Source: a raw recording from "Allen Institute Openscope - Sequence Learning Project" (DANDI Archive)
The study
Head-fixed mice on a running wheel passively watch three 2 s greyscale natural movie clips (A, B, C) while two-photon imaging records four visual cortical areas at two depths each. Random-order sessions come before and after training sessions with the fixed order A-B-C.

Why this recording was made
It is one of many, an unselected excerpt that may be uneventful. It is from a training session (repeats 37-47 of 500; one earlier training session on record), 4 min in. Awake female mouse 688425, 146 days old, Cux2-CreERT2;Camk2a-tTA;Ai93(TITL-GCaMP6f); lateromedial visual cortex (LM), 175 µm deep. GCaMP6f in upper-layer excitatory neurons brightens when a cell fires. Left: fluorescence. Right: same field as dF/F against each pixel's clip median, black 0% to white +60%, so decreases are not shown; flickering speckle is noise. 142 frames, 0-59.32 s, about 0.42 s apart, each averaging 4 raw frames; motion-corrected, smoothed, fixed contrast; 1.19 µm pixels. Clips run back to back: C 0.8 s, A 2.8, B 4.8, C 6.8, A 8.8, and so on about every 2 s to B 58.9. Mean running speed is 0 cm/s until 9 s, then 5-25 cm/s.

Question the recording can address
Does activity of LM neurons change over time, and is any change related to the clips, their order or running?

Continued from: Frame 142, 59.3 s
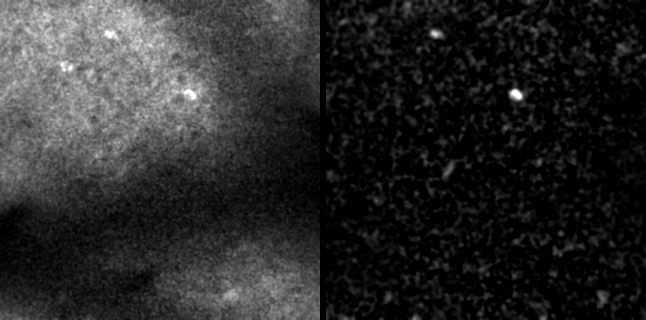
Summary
Upper-layer LM neurons receive visual drive mainly from V1, shaped by recurrent excitation, inhibition and behavioural state. Spiking admits calcium, so GCaMP6f brightens and then fades as calcium is cleared. In this mouse line, population imaging misses most single spikes [PMC8060029], so "silent" means no detectable burst. Visible firing stayed sparse: small groups took turns over 0.4-1 s, with near-silences often late in A. Dendrites lit up with the burst at 3.4 s.

Most of this turnover is a sequence that repeats with the clips. A soma at the edge of the brighter tissue fired in every B, strongest 0.4-1.4 s after onset; only a weak tail was caught at 0.0 s, and 5.5 and 17.7 s were weaker. The crescent-shaped neighbour of the reference ring fired late in nine of ten C clips. A margin soma and a cell beyond the band often fired early in A, and another small group recurred at C's onset. Running after 9 s was not followed by sustained population firing.

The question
Yes for time and clips. Activity patterns at the same clip phase in different repeats correlate at 0.30, against -0.04 at other phases; 300 random realignments of the repeats never exceeded 0.07.

Running is not needed: patterns at rest already resemble those at the same phase during running (0.21 against -0.02). The one complete still cycle had an active area within the range of the eight running cycles (162 against 147-389). Rest lasted only 9 s, so modest modulation cannot be excluded; in other mice its sign varies across visual areas [PMC8967903].

Order cannot be tested here, because B content and following A are inseparable. In a random-order recording of the same field three days later, the B neuron fired in all six B clips, after A, B or grey, and not during other clips beyond a brief tail. The late-C cell fired in all seven C clips. For these two cells content is therefore enough, although training could still have changed response size or timing.

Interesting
1. The B neuron's one complete response at rest (5.5 s, about 43% dF/F, one frame) was weaker than most running ones (56-72%, near display saturation, usually two or three frames). In a recording a day earlier, with the mouse still, its B responses were also mostly small (peaks about 7-57%). Running could raise its gain, but training, focus and chance are confounded. Low confidence; compare many B repeats at rest and running within one session.

2. The neighbouring edge soma bursts before or at four of ten B onsets (10.8, 16.9, 46.9, 58.9 s), but also late in C (20.2 s) and early in A (33.2 s). In random order it fired during grey, A, B and C. Spontaneous or state-linked bursting is more likely than learned anticipation. Moderate confidence; relate its bursts to pupil and running.

3. Of the C-onset group, the upper-edge soma is often raised before B ends. In random order it fired around the end of all six B clips, whatever came next, so late-B content, rather than expectation of C, probably drives it. Moderate confidence; faster imaging and B clips cut short would test this.

